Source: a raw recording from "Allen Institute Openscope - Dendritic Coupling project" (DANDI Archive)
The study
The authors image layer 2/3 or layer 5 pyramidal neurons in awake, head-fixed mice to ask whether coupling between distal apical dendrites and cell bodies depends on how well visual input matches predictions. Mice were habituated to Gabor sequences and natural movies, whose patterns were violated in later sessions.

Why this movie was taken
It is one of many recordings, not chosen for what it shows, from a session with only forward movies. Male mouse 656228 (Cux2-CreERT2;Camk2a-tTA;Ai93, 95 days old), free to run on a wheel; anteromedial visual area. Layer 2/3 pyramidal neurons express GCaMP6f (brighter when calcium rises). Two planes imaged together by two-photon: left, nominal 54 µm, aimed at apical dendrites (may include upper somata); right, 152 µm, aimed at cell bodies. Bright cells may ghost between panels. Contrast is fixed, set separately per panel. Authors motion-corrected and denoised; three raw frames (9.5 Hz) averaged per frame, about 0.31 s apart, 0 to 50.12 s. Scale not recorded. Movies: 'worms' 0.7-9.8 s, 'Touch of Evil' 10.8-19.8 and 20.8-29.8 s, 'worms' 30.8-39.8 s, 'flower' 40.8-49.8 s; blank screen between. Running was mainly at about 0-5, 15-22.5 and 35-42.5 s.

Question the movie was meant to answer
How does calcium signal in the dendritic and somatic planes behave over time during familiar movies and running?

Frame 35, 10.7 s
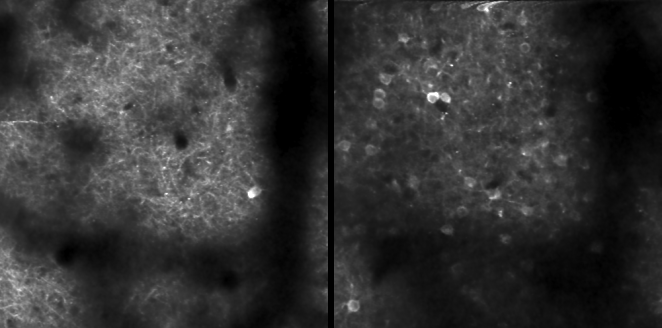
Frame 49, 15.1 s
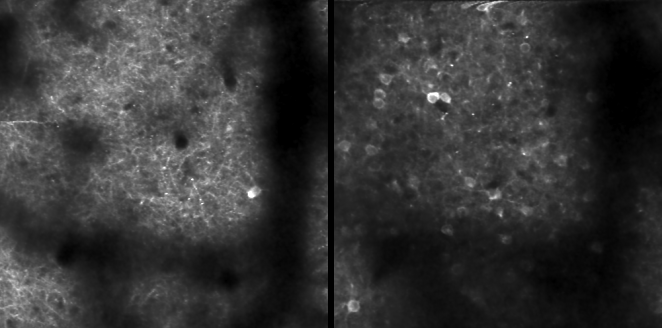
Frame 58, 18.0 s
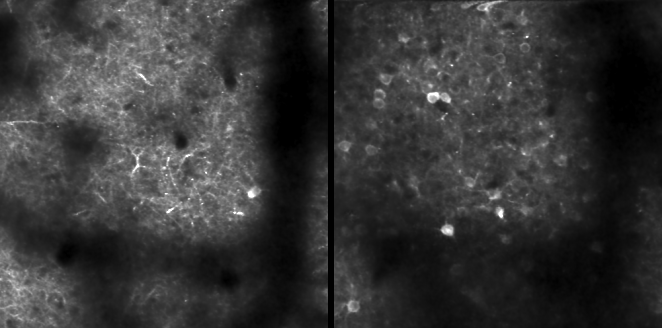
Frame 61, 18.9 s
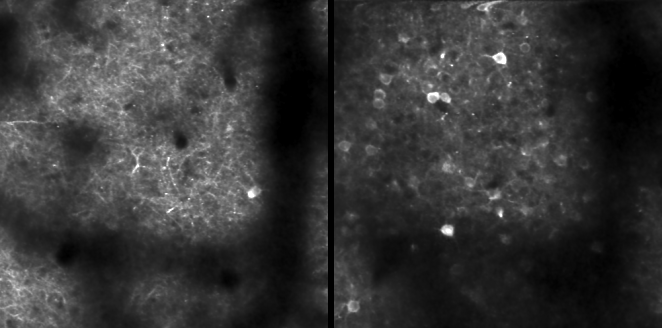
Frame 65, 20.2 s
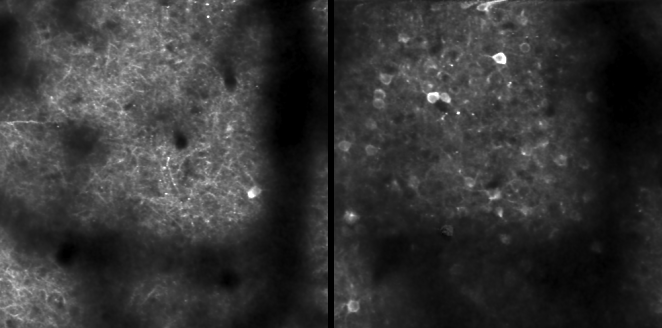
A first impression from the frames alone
The same dendritic group and elongated body flare at nearly the same point in both showings of 'worms'. Seen: bent, curved and lower segments and the elongated body rise together at 7.6 s (frame 25) and 37.5 s (frame 120), their only clear joint flares. Set against the listed movie starts (0.7 and 30.8 s), these are about 6.9 and 6.7 s into the same clip, matching within about one averaged frame. The mouse was mainly still the first time and running the second. The notes treated these as repeated coincidences and did not align them to movie time. Established: visual cortical neurons can respond reliably to particular moments of a natural movie. Inference: this may be one neuron whose soma-to-tuft event is driven by specific movie content across running states, rather than by running or chance. Only two showings exist here and the alignment was found afterwards among many processes.

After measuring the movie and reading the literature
Same film moment, same dendrites, twice
In one mouse, a set of fine brain-cell branches lit up about 6.65 seconds into a film in both of the two showings in this clip, together with a nearby cell that also lit up at other times without them, so branches and cell probably belong to different neurons.

Two limits come first. The clip holds only two 'worms' showings, and the deciding test, all showings in the raw session with cell identity from a stack, cannot be run here. Within this clip the activity groups as a whole show no same-film advantage (4 of 11 peaks matched v 14 of 29 for different films, p=0.8).

The timing itself is confirmed. Five dendrite pieces act as one unit (r 0.93-0.98) and make two large events, one in each 'worms' showing (2 of 2) and none in the three other showings. The tuft reaches half height at 6.65 and 6.66 s, the body at 6.56 and 6.58 s, good to about one 0.31 s frame. None of 96 other windows resembles the first event as closely. Motion and ghosting were excluded. The mouse was nearly still the first time and running the second, when the event was 2.4 times larger.

The one-neuron reading is weak. Of eight clear body events only two come with the tuft. At frames 89 and 125 the body is about as bright as in the joint events while the tuft barely changes (0.03 and 0.00 of its range; pictures 9-10). Fragments in the somatic plane follow the tuft better than the body does, though they lead it by 0.6-0.8 s once. Against separation, tuft and body still correlate at 0.44-0.55 with the joint events removed, but other regions follow the body as well or better. I infer at least two cells; identity was not traced.

Whether the film drives the tuft is likely but unproven (about 0.6). A one-frame match has about a 2% chance per two-event process, and there are 56-72 groups. In the three other recordings with repeated films, same-film peaks do match more often (30 of 79 v 5 of 52, p=0.003), so such responses occur in this dataset. The body is less film-specific: it also fires 6.94 s into one 'Touch of Evil' showing.

The record does not report this, and no source paper was found. Movie-segment tuning in AM-PM in still and running mice is known (PMC10619982), as are sparse, timed episodes of varying gain in V1 L2/3 (PMC8397750). What remains new is one dendritic example in AM, seen twice.

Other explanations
1. One neuron, body to tuft, film-driven (first reader): about 0.1. For: 2 of 2 joint events align, body and tuft within about 0.1 s. Against: 6 of 8 body events lack the tuft; no connecting process seen, and the visible one runs away from the tuft.
2. Chance coincidence: about 0.3. n=2, dozens of processes, no same-film excess in this clip.
3. Running or arousal burst as sole cause: about 0.05. Many other dendrites are active at frames 117-124 during running, which may explain the larger second event; but the first came at 0-1 cm/s, and the 15-22.5 s bout gave only a minor rise at 20.5 s in blank screen.
4. Elapsed time in any film: about 0.05 for the tuft (silent at 6.9 s in 3 of 3 other showings). Open for the body, which fires at about 6.9 s in 3 of 5 showings (body r 0.87 between first 'Touch of Evil' and second 'worms').
5. Motion, focus, crosstalk, screen light: under 0.02.

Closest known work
Nearest: PMC10619982 (opened at passages): 97% of thalamo-cortical units, including AM-PM, are tuned to movie segments, in still or running mice. Same: area, segment tuning, both states. Differs: units over many repeats, not dendrite calcium.
PMC8397750 (opened at passages): V1 L2/3 neurons respond to a movie in sparse episodes precise in time, variable in gain. Same: sparse timed events of changing size. Differs: V1, across weeks.
PMC6974354 (opened at passages): L5 tuft branches of one neuron correlate at r 0.92; events attenuate from soma to tuft; coupling unchanged by locomotion or stimulus. Differs: L5, V1, gratings, identity reconstructed.
PMC10860604 (opened, word search only): somata v apical dendrites under pattern violation.
Left as new: only a single example in AM layer 1 dendrites, n=2 showings.

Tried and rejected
Tuft ghosting, body ghosting, motion, duplicate frames, screen light: rejected. Three-frame averaging cannot create the event, since separate segments light up over 2-3 consecutive frames, but it limits timing to about 0.3 s. Authors' denoising could smooth traces or share signal between neighbours; raw data were not available, so this is unchecked, though it would not align two events 30 s apart. The excerpt holds only 2 'worms' showings, so selection of a lucky pair remains possible. Not a projection.
A left-plane dendrite above the body (144,79) was tested as its own tuft: r 0.44, active at frame 119 when the body is silent and silent at frames 25, 30, 72 and 157: rejected.
Rotating the whole trace was not a useful null, as it keeps the fixed lag (26 of 160 match). A lag scan did not separate film from elapsed time (4 groups at lag 95, 5 at lag 32). Same-mouse session a week later has no 'worms'. The other mouse shows no common 'worms' burst at 6.9 s in three showings.

